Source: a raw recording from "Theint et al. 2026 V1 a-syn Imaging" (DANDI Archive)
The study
Lewy body dementias involve alpha-synuclein aggregates in cortical neurons and impaired visual perception. Thy1-jRGECO1a mice received alpha-synuclein pre-formed fibrils, which seed such aggregates, or a control solution in primary visual cortex (V1), and were imaged awake through a cranial window over the following months.

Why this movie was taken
It is one of many recordings made to measure spontaneous and visually evoked activity. Mouse 432, head-fixed, 5 months after injection (fibrils or control not stated); V1 upper layers, 41 µm deep. The red calcium indicator jRGECO1a brightens in neurons and their processes when they fire; it does not report aggregates. Left: fluorescence. Right: same field, dF/F against each pixel's 30th percentile in the clip, black 0% to white +90%; faint flickering grain is photon noise. By protocol, gratings drifting in one of 8 directions were shown to the opposite eye for 1 s, with 3 s of gray between; onsets and directions are not in the file. Excerpt of 59.6 s, 150 frames, each averaging 4 raw frames (10 Hz), so 0.4 s apart; smoothed, rigidly aligned, depth motion and bleaching uncorrected. Pixels 1.1 µm.

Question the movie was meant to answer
Which neurons and processes in this field change fluorescence during grating presentation, when, and how strongly?

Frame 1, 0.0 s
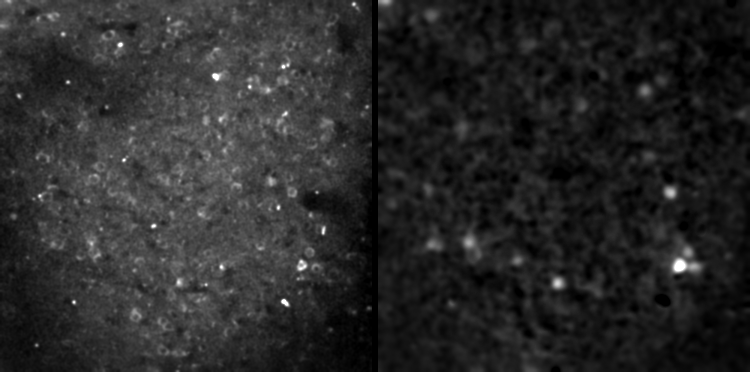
This is a patch of upper visual cortex in an awake mouse, where cell bodies sit in a dense mat of dendrites and axons threaded by blood vessels. Spikes open voltage-gated calcium channels, and the calcium that enters brightens jRGECO1a within tens of milliseconds. Pumps and buffers then clear it: in Thy1-jRGECO1a mice, V1 responses to gratings fell by half in about 0.11 to 0.18 s [PMC6181368], so a signal lasting over a second implies firing that lasts too. In mouse V1 generally, neighbours of different grating preference are largely intermixed, so each stimulus should recruit a scattered subset. The test is whether such subsets recur at roughly 4 s intervals.

Many somata appear as rings because the indicator is largely excluded from the nucleus, yet only a few rise strongly: most of all a cell within a tight cluster on the side of a large vessel, then two isolated somata and a fainter pair, one of them ring-shaped. The neuropil is also modestly raised across the field, by roughly a tenth, so axons and dendrites share some drive. This could be spontaneous or the tail of a visual response; one frame cannot say. Most of the brightest compact spots in raw fluorescence lack a matching dF/F signal, so they are probably jRGECO1a accumulated in lysosomes, which is known in V1 neurons [PMC4846379], or autofluorescent material; they cannot be read as alpha-synuclein.

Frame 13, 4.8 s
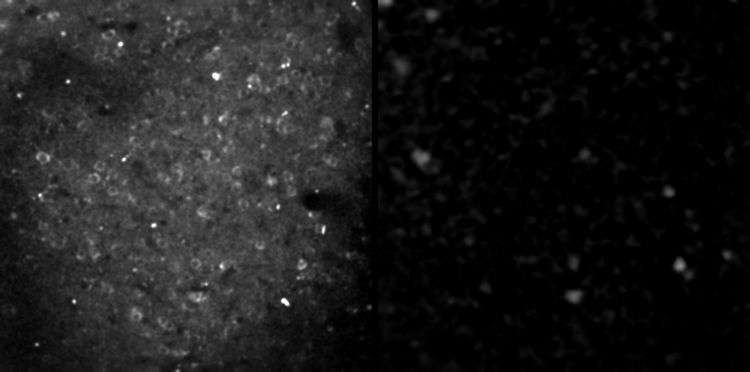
Activity passes through changing, sparse sets of neurons, with one broad neuropil rise between two firings of the same pair. The bright clustered cell and the isolated soma about 80 µm from it stay raised at 0.8 s and are largely back to baseline by 1.6 s, as expected when firing stops and calcium is cleared. The neuropil drops at 0.4 s, then lifts from about 1.6 s, is highest near 2.0 s and stays raised until about 4.0 s, suggesting some 2 s of broader synaptic drive. Scattered somata brighten within it, one of them strongly at 3.2 to 3.6 s.

By 4.0 s the original pair is active again as that lift ends, and both are fading at 4.8 s. The spacing fits the stimulus cycle, but one repeat could be spontaneous co-firing; if visual, it would suggest broad tuning, unless direction repeated. A ring-shaped cell on the opposite side of the field peaks at 3.6 s and remains weakly raised, while a soma low in the centre is newly bright as the neuropil falls quiet. The rings that sharpen or fade in raw fluorescence are mostly these active cells, so calcium itself explains the change.

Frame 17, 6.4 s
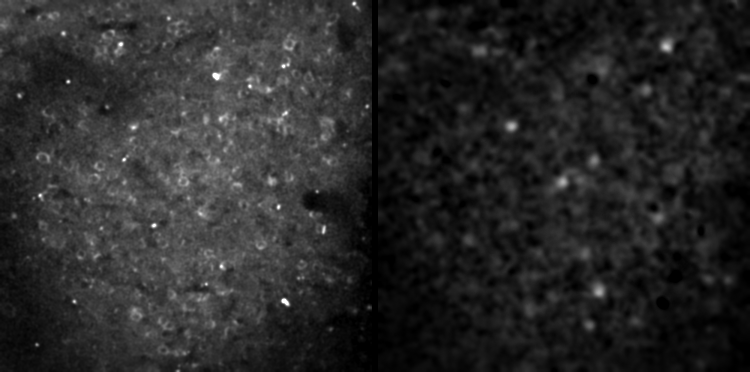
Activity switches from a few firing neurons, through a brief lull, to a rise shared across the neuropil. The ring-shaped cell raised since 3.2 s and the low central soma are both nearly back to baseline by 5.6 s, as calcium is cleared. A new ring-shaped neuron peaks at 5.2 s and fades. By 6.0 s a smaller, brighter profile about 20 µm away is active instead, probably a neighbouring cell.

From 6.0 to 6.4 s the neuropil brightens across the patch, and several other somata join it. Axons and dendrites firing together would explain this, either through grating-driven input or an arousal change. Its peak comes about 4.4 s after the earlier neuropil peak at 2.0 s, close to the stimulus cycle. The original pair fired at 4.0 s, between the two peaks, so if both follow the cycle they do so at different phases. The compact bright spots stay dark within the lift, supporting their reading as inactive material and arguing against a uniform gain change.

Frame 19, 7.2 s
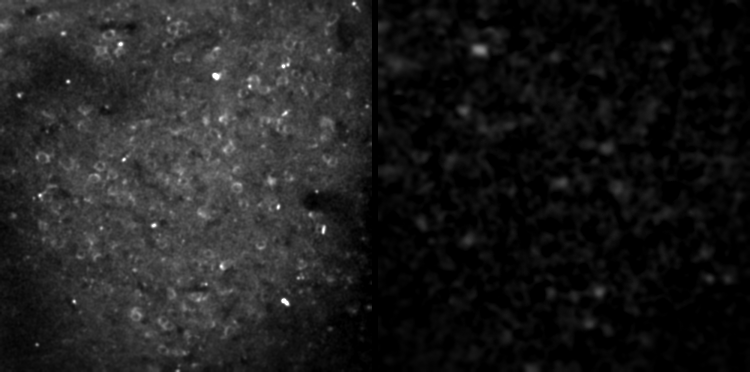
The broad neuropil rise ends within 0.4 s, and activity returns to a sparse set of cells by 6.8 s. Several somata that brightened with it also drop, as expected when shared synaptic drive stops and calcium is cleared. The fall needs no extra cause, since 0.4 s is more than twice the half-decay of Thy1-jRGECO1a signals in V1 [PMC6181368].

As the neuropil quiets, a cell in a tight group of rings and an isolated soma near the vessel-rich corner brighten on the opposite side of the field from the original pair. They are different cells: the original pair is at baseline throughout, so it has not fired again early. Another soma lower on that side flashes at 6.8 s, and one across the field is a fading member of the 6.4 s set. By 7.2 s only the cell in the ring group is clearly raised, suggesting more or longer firing there, with a low central soma fading from the broad rise.

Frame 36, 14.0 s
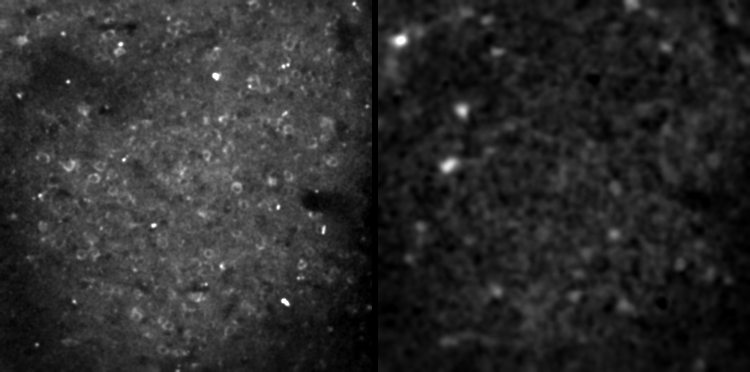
Two patterns now alternate: a recurring trio of neurons and broad neuropil lifts between its firings. The clustered cell and its isolated partner, the original pair, are active at 8.0 s with a third soma about 200 µm away. All are quiet in a deep lull by 9.6 s, and the pair fires again from 12.0 s, with the third soma clear by 12.8 s. Counting 4.0 s, the clustered cell has started every 4 s three times running, which is hard to credit to chance and favours a link to the stimulus cycle. Firing in each cycle would mean that these cells are little tuned to direction, unless the direction repeated, or that they follow something other than the grating itself.

Between these events a different soma peaks at 10.4 s during a neuropil lift, with a faint extension that may be a proximal dendrite. It is dimmer at 11.6 s and gone by 12.8 s, as calcium is cleared. The neuropil lifts most strongly at 14.0 s, now with three other strongly active somata on the opposite side while the pair falls silent. The lifts at 2.0, 6.4, 10.8 and 14.0 s are also about 4 s apart, roughly 2 s out of step with the trio, although a further lift at 8.0 s coincides with it.

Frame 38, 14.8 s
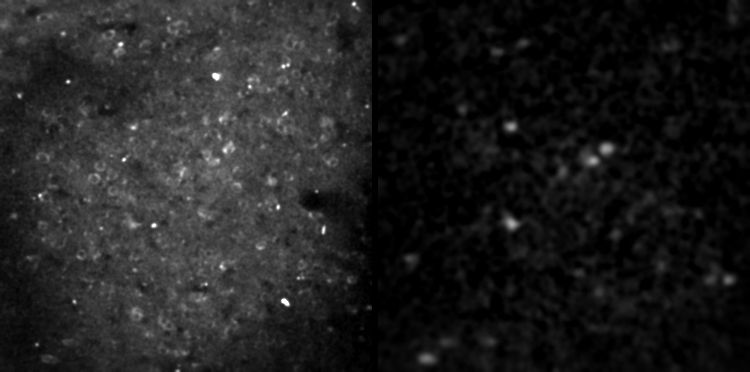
The neuropil rise collapses and firing passes to a different set of neurons. All three somata that were strong at 14.0 s drop sharply by 14.4 s, two of them keeping a weak signal, while a tight central group brightens. Its closest two profiles may be neighbouring cells or two sides of one soma. One of these fades by 14.8 s, but the other two members stay raised, probably through longer firing. A soma to one side, already faint at 14.4 s, grows stronger, and another lights only at 14.8 s, so recruitment is staggered. This could be a late or differently tuned visual response, or local spontaneous firing; adjacency alone does not show coupling.

A fall of about half or more in 0.4 s is what jRGECO1a clearance allows once spikes stop. The inactive compact spots keep their brightness across the handover, so the plane probably did not shift and the change is mainly one of calcium.

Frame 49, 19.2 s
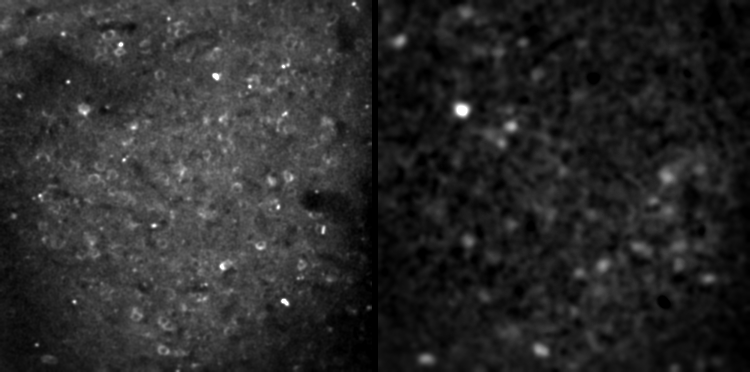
The circuit passes from sparse firing through a deep lull and then into a broad rise. At 15.6 s one soma beneath a vessel-rich corner, one of the three strong at 14.0 s, brightens strongly while a member of the central group stays raised. Both are quiet by 16.4 s, and two somata about 80 µm apart fire together: the original pair again, about 4 s after its 12.0 s event. By 16.8 s they are almost alone in near-silent neuropil, so these cells can be active without widespread local input. A different single soma replaces them at 17.6 s.

The corner soma is active again at 18.4 s, before the neuropil lifts fully, and is still bright at 19.2 s as many weaker somata join, including one seen at 14.8 s. That order suggests strong drive or early recruitment of this cell, possibly by a grating it prefers. The lift comes about 5 s after the 14.0 s one, with a mild rise between, and arousal could contribute to such variation. The pair's timing is steadier and keeps the case for a 4 s rhythm. The dark bands at 19.2 s are probably vessels standing out because they hold no indicator while the neuropil around them brightens.

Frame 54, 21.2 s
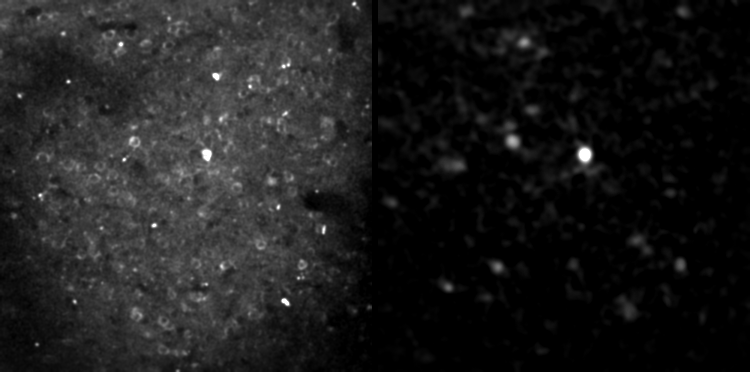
The shared rise winds down over about 1.5 s while a few neurons fire strongly in succession. The soma that led the rise drops by 19.6 s and is gone by 20.0 s. At 20.0 s the original pair lights abruptly on the vessel side, about 4 s after its last event, with a profile touching the isolated partner. The clustered cell stays bright through 20.8 s, probably through continued firing, and is nearly dark at 21.2 s.

As the neuropil quiets, a central soma brightens at 20.8 s and is stronger at 21.2 s, joined by a weaker ring-shaped cell some 80 µm away. Faint thin lines beside the central soma are probably its proximal dendrites carrying calcium. Its firing after the shared rise could be an offset response or spontaneous.

The shared rise lasts about 2 s, longer than a 1 s grating plus the fast clearance of jRGECO1a, so some synaptic activity probably outlasted any single stimulus. The inactive compact spots change little within it, as expected if the rise is calcium in axons and dendrites.

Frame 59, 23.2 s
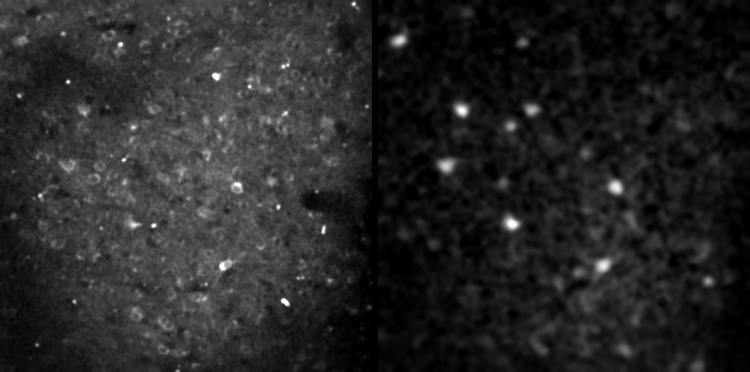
The circuit falls into a near-silent lull, then a set of neurons seen in earlier lifts fires again as the neuropil slowly rises. At 21.6 s the central soma is almost the only strong signal, so local firing there outlasts the shared activity. It fades through 22.0 s and is faint by 22.4 s; since calcium clears faster than this, its spiking probably tailed off gradually.

A low soma flashes at 22.0 s. A triangular soma, probably pyramidal, then lights at 22.4 s and stays raised, with the corner soma following strongly at 22.8 s. Together with a third cell near the field edge, these are the three that were strong at 14.0 s, so this group recurs. By 23.2 s three more widely spaced somata have become strong, two of them faint beforehand. One carries an oblique extension that may be a dendrite.

This lift peaks about 4 s after the 19.2 s one, and the original pair stays silent in it, so the two groups again occupy different phases. That strengthens the case for a stimulus-linked cycle. The gradual build and the unbrightened compact spots make depth motion an unlikely cause, but arousal could still contribute.

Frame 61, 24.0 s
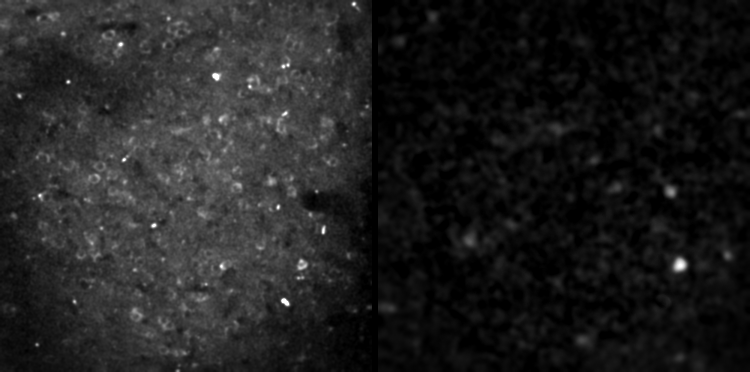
The population event fades across the field, and firing passes to the original pair. The widely spaced somata active at 23.2 s, including the triangular one, dim together by 23.6 s while some neuropil signal persists, and nearly all are at baseline by 24.0 s, with the neuropil reduced by about half from its peak. A shared end suggests that common drive stopped and calcium was cleared. The lift lasted about 1 to 1.5 s, which fits a grating response, though an arousal change could do the same.

On the vessel side the clustered cell brightens strongly at 24.0 s with its partner about 80 µm away, as they did at 20.0 s. They start as the shared lift wanes, for the second cycle running. This handover could be an offset response, a different stimulus preference, or a movement tied to the stimulus. Depth motion is a poor explanation: the triangular cell dims in place without changing shape, the clustered cell brightens as it fired before, and the compact spots beside it hold steady. Rings that fade or emerge in raw fluorescence are therefore mainly cells losing or gaining calcium.

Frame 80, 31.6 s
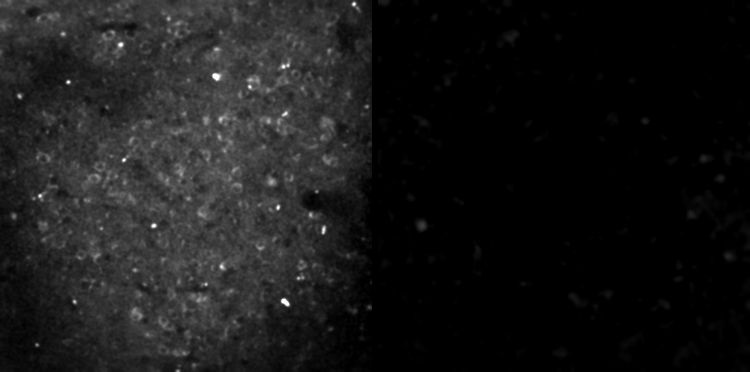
The circuit alternates between two recurring groups of active cells, with deep lulls late in the interval. The original pair strengthens by 25.2 s in quiet neuropil, is dark at 26.4 s, and is back at 28.0 s with the third soma of the earlier trio, again 4 s after its 24.0 s onset.

A different set, including the corner soma, a cell high in the field and a central soma, is raised at 26.4 s and again at 30.0 to 30.4 s. That 4 s return, with neuropil raised both times, fits the stimulus cycle at the phase opposite to the pair. Within the first of these events a lower vessel-side soma fires far more strongly at 26.8 s than in any earlier lift and fades over about 0.8 s. One such strong response among weak ones is what a direction-preferring cell would give if its preferred grating had just been shown, though this is a guess without stimulus times.

At 29.2 and 31.6 s the neuropil drops below its usual level across the field. Shared input has probably paused; recovery at 30.4 s argues against bleaching. Because each group dims in place and compact spots stay steady, the alternation reflects calcium rather than a change of focal plane.

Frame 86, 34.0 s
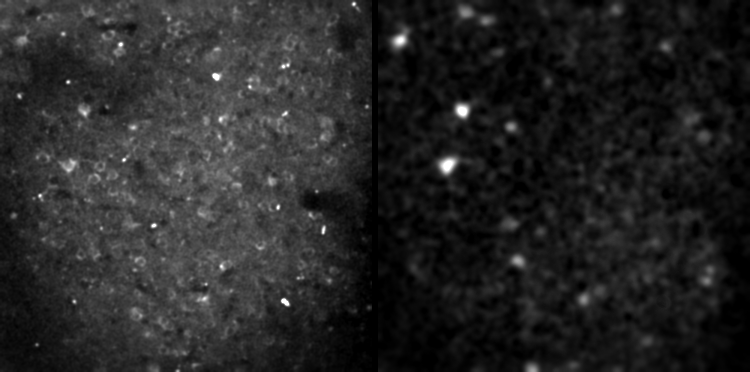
A compact group of neurons fires out of the lull, and about 2 s later activity moves to the opposite, widely spaced group. At 32.0 s two or three touching somata on the lower vessel side brighten abruptly with a mild neuropil lift. One is the clustered cell of the original pair, and its isolated partner is weakly raised too, 4 s after their 28.0 s event; the touching neighbour is a stronger recruit than before. The group's members fade unequally and are nearly dark by 33.2 s, longer than calcium clearance alone would need, so they probably fired for several hundred milliseconds.

In quiet neuropil, a few central somata then brighten weakly and in staggered order. By 34.0 s the neuropil lifts again and the triangular soma, the corner soma and the cell near the field edge become strong, the same three as at 14.0 and 23.2 s. This lift comes 3.6 s after the 30.4 s one and about 2 s after the pair, so both groups keep their phase. The three cells emerge together in raw fluorescence, as expected when dim cells fill with calcium, with the same outlines as before.

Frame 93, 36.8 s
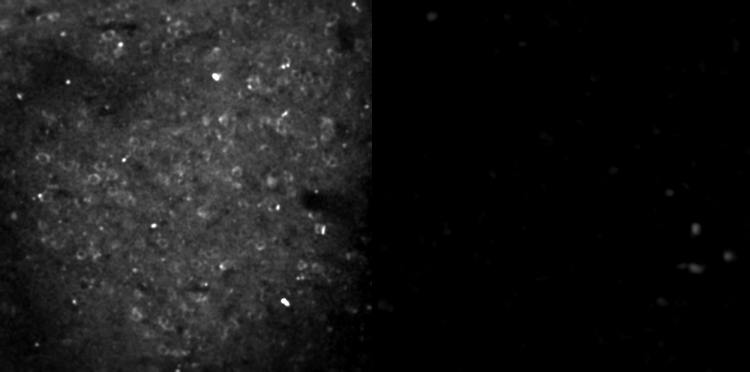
Strongly active neurons sustain firing for over a second, then activity moves to the vessel side and the whole circuit drops into a deep lull. Of the three strong somata, the triangular one stays bright through 35.2 s and clearly weakens only at 35.6 s. The corner soma dims by 34.4 s but is bright again at 35.2 s, and such unequal changes are better explained by separate firing bursts than by a focus shift. Two somata high in the field join at 34.8 s, one of them outlasting the other, under raised neuropil.

By 36.0 s the strong cells have gone dark and the original pair is active on the vessel side, 4 s after its 32.0 s event and again at the end of the other group's firing. Some small frame-to-frame change in the inactive compact spots allows slight motion here, but not enough to create this recurring handover. The neuropil stays raised for about 2 s, longer than a 1 s grating and the fast calcium clearance would give, so lasting drive or arousal probably extended it.

By 36.8 s the neuropil is below its usual level everywhere, with a few vessel-side cells still weakly raised. Shared input has probably paused.

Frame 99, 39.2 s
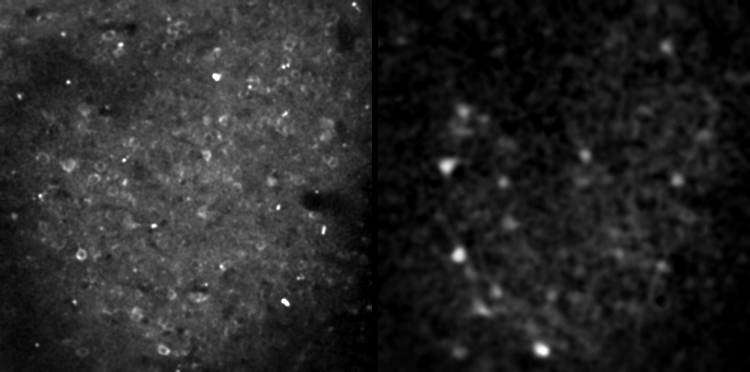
The circuit climbs out of its lull in stages, ending in strong firing by a few neurons within a broad rise. Vessel-side cells fade by 37.6 s, as calcium is cleared. A central soma begins to brighten by 38.0 s in nearly silent neuropil, then stays raised to varying degrees, so it is recruited before the broader input. The neuropil lifts from 38.0 to 38.4 s, about 4 s after the 34.0 s lift began, which again favours stimulus-linked drive; arousal remains possible.

Recruitment is uneven. One low soma flashes at 38.4 s and is almost gone by 38.8 s. By 39.2 s three others are strong: the triangular soma active at 34.0 s, a ring-shaped cell already faint at 38.8 s, and another low soma faintly raised at 38.4 s. An elongated profile nearby may include a dendrite. The other two members of the triangular cell's group, the corner soma and the edge cell, respond weakly or not at all this time, so membership varies from cycle to cycle, as it would if each cell preferred different gratings.

The inactive compact spots do not brighten with the neuropil, arguing against a uniform gain change. Their brightness is less steady than usual at 39.2 s, however, so slight motion may have sharpened this last step.

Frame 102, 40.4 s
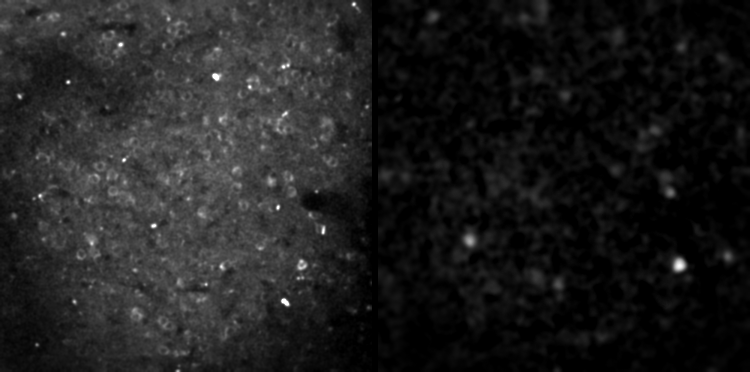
The broad event ends over about a second, and firing passes back to the original trio as shared input falls away. At 39.6 s the triangular and ring-shaped cells are already dimming, while the lowest soma stays strong and the elongated profile brightens with a small neighbour. Two somata between the triangular and ring-shaped cells also appear briefly. Such unequal timing suggests that cells within the event ended their firing separately rather than fading through one shared gain change.

By 40.0 s nearly all of this set is close to baseline, though the neuropil is still modestly raised and falls further at 40.4 s. The clustered cell is already active on the vessel side at 40.0 s and is strong by 40.4 s, with its isolated partner. A cell about 20 µm from the ring-shaped one brightens with them; it is the third member of the earlier trio.

The pair thus returns 4 s after its 36.0 s event. Repeated timing at the close of the other group's firing fits an offset response or a second phase of stimulus drive, and is hard to explain as chance spontaneous firing. Slight motion at this handover cannot be excluded, but the trio's recurrence does not depend on it.

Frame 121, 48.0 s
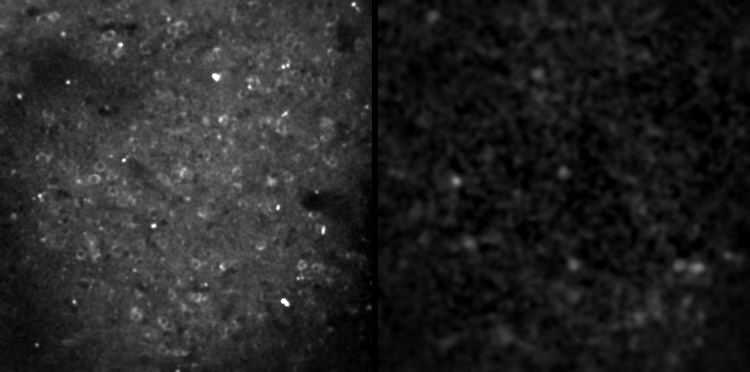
The circuit keeps its alternation with weaker firing, apart from one strong but brief population event. By 41.2 s the original trio is dark, and at 41.6 s another soma fires strongly in quiet neuropil. By 42.8 s it has faded, and two weak profiles beside its position join several scattered, weak cells.

At 43.2 s the neuropil lifts across the field, about 4 s after the 39.2 s lift, and four somata brighten strongly at once, three of them in the lower half. Most fall by 43.6 s and all are quiet by 44.4 s. This set differs from the triangular cell's group, as expected if another grating preference were recruited, though that is a guess. The original pair follows at 44.4 to 45.2 s, weaker than before, keeping its place after the lift.

At 45.6 to 46.0 s the neuropil falls below its usual level almost everywhere; its recovery again argues against bleaching. The triangular soma flashes at 46.4 s, another former lift member brightens at 47.2 s, and a mild, broad lift peaks at 48.0 s. Two touching lower vessel-side cells are then weakly raised: probably the clustered cell and its neighbour. Each has also been active without the other, which suggests flexible recruitment rather than fixed coupling.

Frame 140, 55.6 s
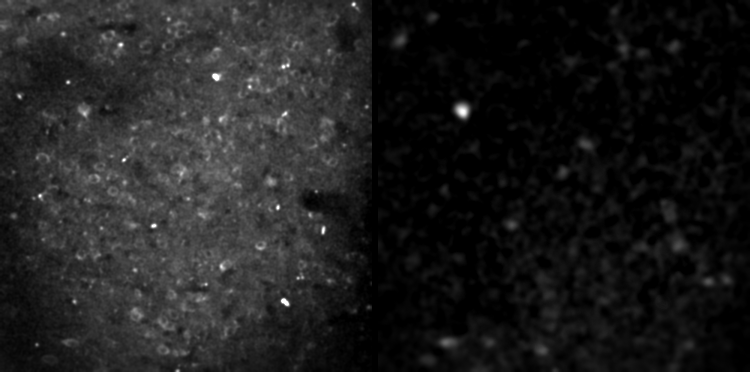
Firing keeps moving between small groups of neurons under two neuropil lifts, ending with one neuron that outlasts its companions. The neuropil is near-silent for most of 48.4 to 50.0 s and again at 52.4 to 53.6 s, while a few somata remain active, including one bright cell with a dim neighbour at 53.2 s. These isolated signals suggest local firing without broad input.

Between the lulls one continuous lift runs from 50.4 to 52.0 s and is highest near 51.2 s. At that time the triangular soma and a central soma are strong again, and the lower vessel-side cell of 26.8 s fires as strongly as it did then, 24.4 s earlier, having been weaker in the cycles between. That selectivity is what a return of a preferred grating would produce, but the directions are unknown. The original pair barely responds after this lift: its clustered cell is only weakly raised at 52.0 s.

At 54.0 s the next lift begins, and by 54.4 s three widely separated somata are strong. By 55.6 s two have faded, while the corner soma stays bright in quiet neuropil, probably through continued firing. These lifts begin 3.6 s apart, so they support the 4 s cycle rather than opposing it.

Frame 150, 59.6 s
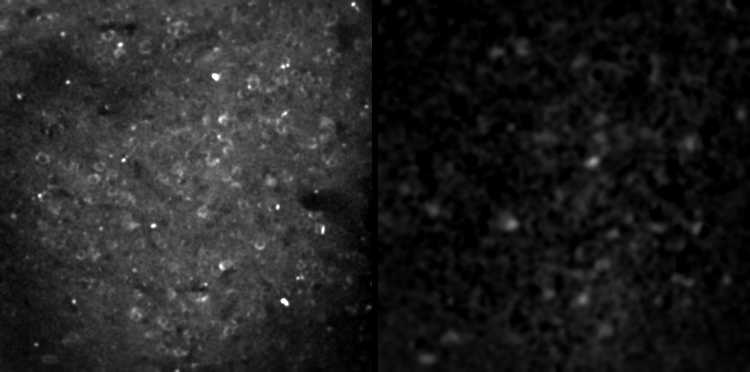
Firing returns to the original pair on the vessel side, then moves to the centre, and the last population event decays gradually. The corner soma that outlasted its companions at 55.6 s is already faint at 56.0 s and gone by 56.4 s, in raw fluorescence too, as expected when its firing stops and calcium is cleared. The clustered cell and its isolated partner are bright instead, strongly again after two weak cycles, and persist at 56.8 s as the neuropil falls quiet. They are nearly dark by 57.6 s.

Two adjacent profiles then brighten in near-silent neuropil and strengthen by 58.4 s, when a central soma and several weaker cells join under a broad lift. The central soma dims at 58.8 s, while a cell above it is strongest only then. By 59.6 s only weak, scattered signals remain, so these cells start and stop separately.

This lift comes about 4 s after the 54.0 s one, and the pair fires between them with a mild lift of its own at 56.4 s. The clip therefore ends as it ran: two phases of activity repeat every 4 s, about 2 s apart, with membership and strength that vary. The rhythm ties them to the stimulus cycle, but without onset times neither phase can be identified as the grating.

